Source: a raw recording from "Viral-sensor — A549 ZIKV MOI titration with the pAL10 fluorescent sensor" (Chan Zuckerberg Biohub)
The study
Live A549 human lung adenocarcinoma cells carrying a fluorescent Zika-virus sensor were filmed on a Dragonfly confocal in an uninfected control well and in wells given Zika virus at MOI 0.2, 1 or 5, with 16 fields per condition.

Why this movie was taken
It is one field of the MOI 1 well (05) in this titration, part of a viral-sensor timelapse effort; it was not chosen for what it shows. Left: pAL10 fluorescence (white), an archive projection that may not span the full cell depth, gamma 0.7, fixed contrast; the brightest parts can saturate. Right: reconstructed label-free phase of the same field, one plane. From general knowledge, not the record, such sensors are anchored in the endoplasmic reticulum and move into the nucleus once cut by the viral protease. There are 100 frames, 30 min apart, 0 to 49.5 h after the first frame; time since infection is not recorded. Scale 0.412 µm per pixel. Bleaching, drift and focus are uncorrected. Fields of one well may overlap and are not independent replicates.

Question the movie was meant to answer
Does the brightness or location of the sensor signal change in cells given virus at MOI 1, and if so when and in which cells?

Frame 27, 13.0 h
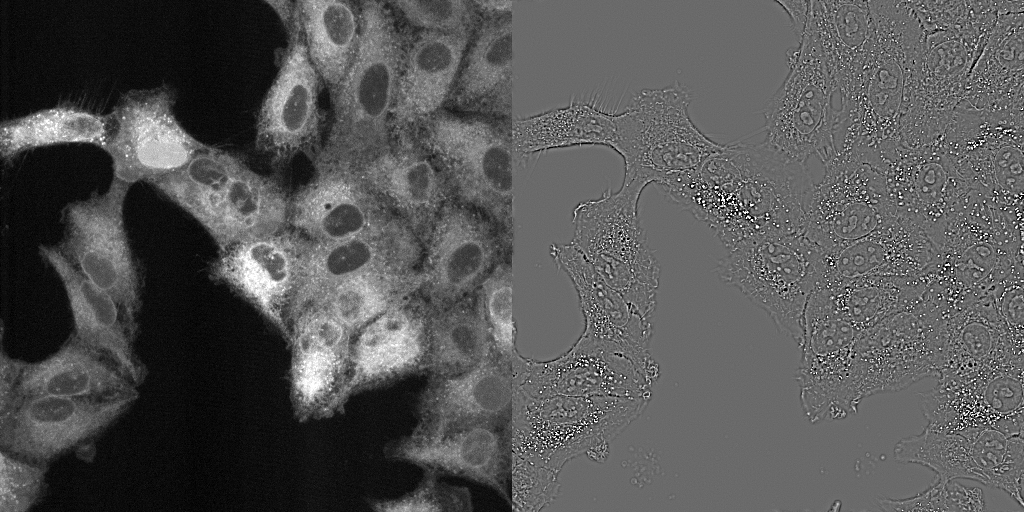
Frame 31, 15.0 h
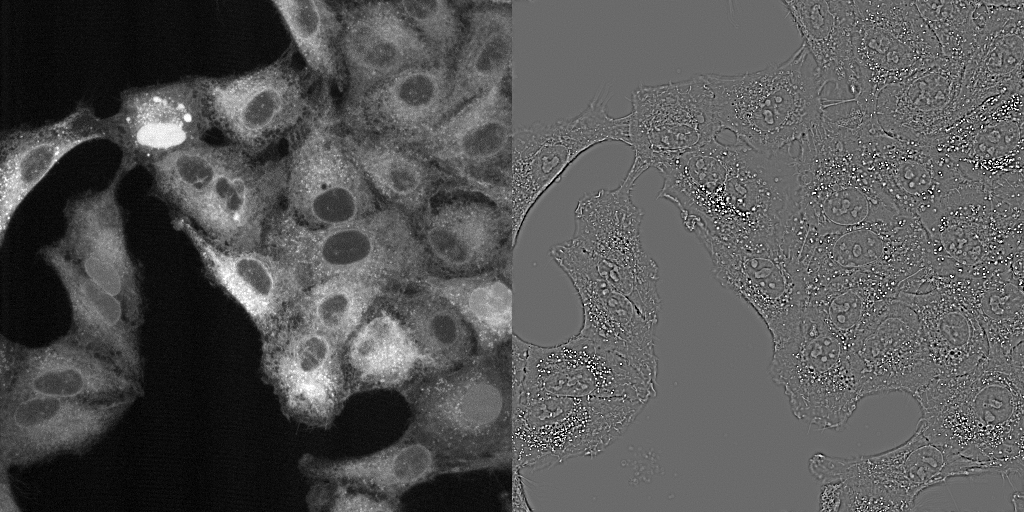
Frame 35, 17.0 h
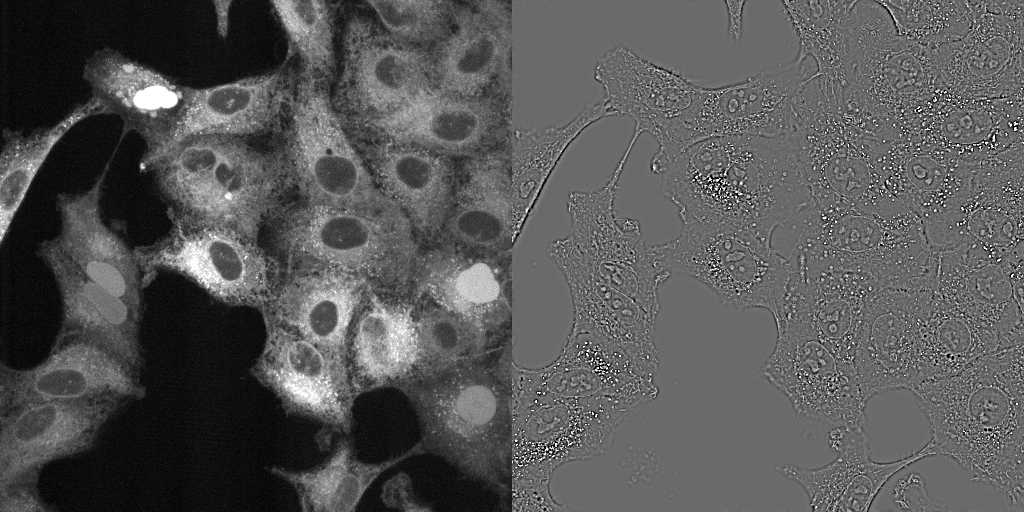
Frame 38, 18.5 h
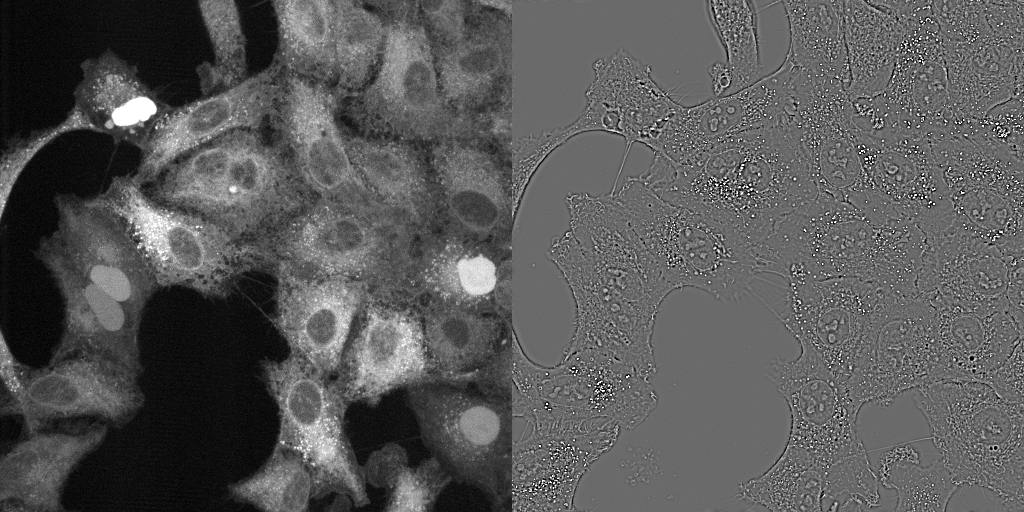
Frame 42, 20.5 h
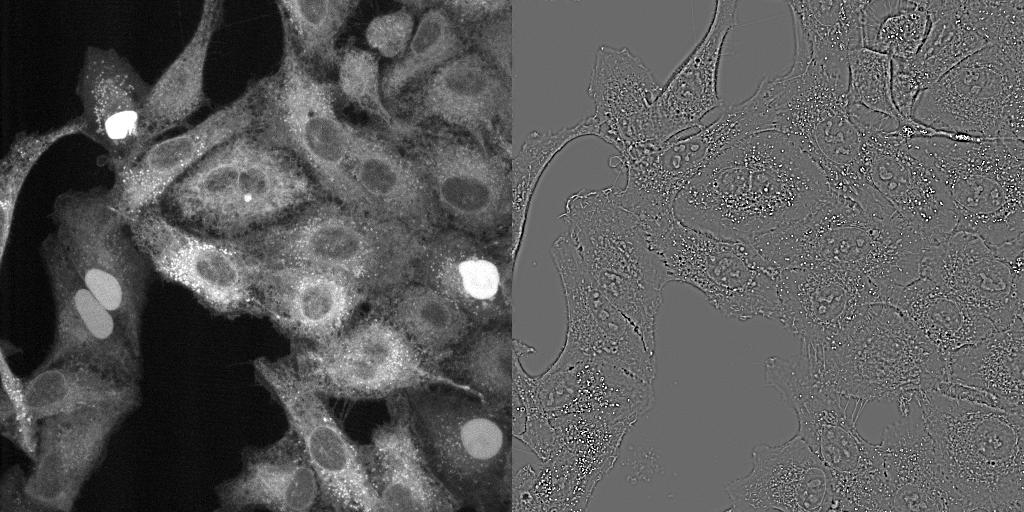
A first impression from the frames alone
One bright sensor body stays beside the paired nuclei for more than a day. Seen: the round cell carries several intense clumps up to about 11 h. From about 14–15 h a single compact bright spot lies next to its nuclei. It remains there, usually at their junction, in most views to 48.0 h, slowly fading while the cell migrates. The notes follow the clumps shrinking but not this lasting body. Inference: it could be an aggresome gathered at the centrosomes, an ER whorl, a lysosome holding indigestible sensor, or a retained midbody remnant after failed cytokinesis.

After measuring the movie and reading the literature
Small dark body by nucleus turns lastingly bright
In one cell that seems to have failed to finish dividing, a small dark ringed body beside a nucleus turned bright within an hour and a bright body then stayed for about 35 hours; a ruptured mini-nucleus invaded by sensor-carrying membrane is the likeliest but unproven explanation.

What cannot be tested comes first. There is no DNA, lamin, ER or lysosome marker, and there is one event in one cell, so the cause is inferred.

The lasting bright body is real, but its start differs from the first account. A rounded cell with intense sensor clumps splits into two lobes at about 8 h and is one cell with two nuclei by 11.5 h, which looks like a division whose last step failed. The clumps then thin out: near-saturated pixels fall from 508 at frame 20 to 0-2 at frames 27-29.

What precedes the spot is a small dark body with a bright rim beside the lower nucleus, frames 20-28. Between frames 28 and 30 its centre goes from about 50 to 230 linearised units, 0.8 um from the old centre. The bright body, about 2.5-3.5 um wide, is followed in 72 of 72 frames to 49.5 h. It begins at the outer pole of one nucleus and only later sits between the two. Its fading mostly follows that of the whole cell.

The likeliest reading, at about 60%, is a micronucleus that ruptured and was invaded by ER. The nearest paper opened, PMC6465242, shows in fixed, DNA-labelled HeLa cells that intact micronuclei have ER only at the edge and collapsed ones are intensely filled. Here the rim (median 1.29 of outside) matches this cell's nuclear envelopes (1.27-1.41), and phase shows by eye a smooth faint outline that is not seen once the spot appears. The main nuclei stay dark, so no viral cleavage is needed.

Against it: a bright rim is not specific, since 30 of 106 dark bodies have one. A bright crescent hugged the dark body at frames 20-22, so an ER-coated vacuole that filled remains possible. Phase intensity did not separate the two states. An aggresome is less likely, because the body appeared at full size away from the junction.

Among 103 dark bodies that could be followed in six movies, 1 became a lasting bright body: this one. None of 69 did in the other five movies. This says rare, not virus-dependent.

Imaging: a projection could place a separate bright object over or near the ring, and 30-min sampling cannot exclude a swap at frames 28-29. Saturation, refocus and repeated frames do not explain the onset. What is left as new is only a longer, live, unlabelled single case; Hatch et al. 2013 could not be opened. A DNA dye with lamin B1 or cGAS in this line would settle it.

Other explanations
1. ER-wrapped vacuole or lysosome/autophagic body that filled with sensor (about 18%). FOR: crescent clump round it at f20-22; crowd of granules nearby; bright rims are common on dark bodies (30 of 106). AGAINST: none of the other 102 followable dark bodies filled; weak phase contrast.

2. Aggresome or ER whorl at the centrosome (about 10%). FOR: later seat in the notch between the nuclei. AGAINST: born at the outer pole where the ring was, at full size within an hour.

3. Unrelated spot arriving at or overlying the ring in projection (about 9%). AGAINST: 0.8 um offset, and the ring is gone when the spot appears. Not excluded.

4. Retained midbody remnant (about 2%). AGAINST: appears about 6 h after splitting, at the far pole, where a dark body was.

5. Virus-cut sensor imported into an intact micronucleus (about 1%). AGAINST: both main nuclei of this cell stay dark while other cells' nuclei are uniformly bright.

6. Display or imaging artefact as the whole cause: excluded for existence of the body (moves with the cell for 72 frames; 0 saturated pixels at f29-30; field sharpness 11.3-12.5 with no jump at f28-30).

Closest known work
NEAREST: PMC6465242 (passages opened). In fixed HeLa cells, collapsed micronuclei are filled with ER (PDI), much more intense than over the rest of the cell; intact ones show ER only round the edge. Same two appearances, ring and solid. Differs: fixed, DNA-labelled, other cells. Left as new here: only an unlabelled, single-case time course of ring to solid and 35 h of persistence. It cites Hatch et al. 2013 (Cell) for ER invasion; that paper could not be opened, so a live version may already be in it.
PMC8605325 (passages opened): micronucleus rupture is frequent and lasts the rest of interphase.
PMC11445188 (passages opened): laser-induced micronucleus rupture and repair proteins; no ER-filling course in the passages read.
PMC8080619 (passage opened): review; the matched passage concerns ER in envelope reformation.
PMC9894866: no match to ER terms.
PMC9640912 (passages opened): comparable ER-anchored GFP-NLS protease reporter; no lasting bodies in the passages read.

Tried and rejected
Clumps simply shrinking into the spot: against, since near-saturated pixels were 0-2 at f27-29. Permanent seat at the nuclear junction: against, for the first hours. Special decay of the body: most of the fall matches the cell's dimming.
Bright rim as a specific sign of a micronucleus: rejected, because 30 of 106 dark bodies have it. Phase core mean as a test: no difference, 86-103 throughout; the outline is by eye only.
My late-vacuole rim values of 1.18 and 1.23 in a check came from a local search that left the vacuole (core/out 0.87-0.88); the tracked value is 1.13. The dark tracker in a check jumped into the nucleus at f27 and was redone in a check. Nuclear segmentation failed in several frames, so distances are quoted only where both nuclei were found. Virus dependence cannot be tested with n = 1.

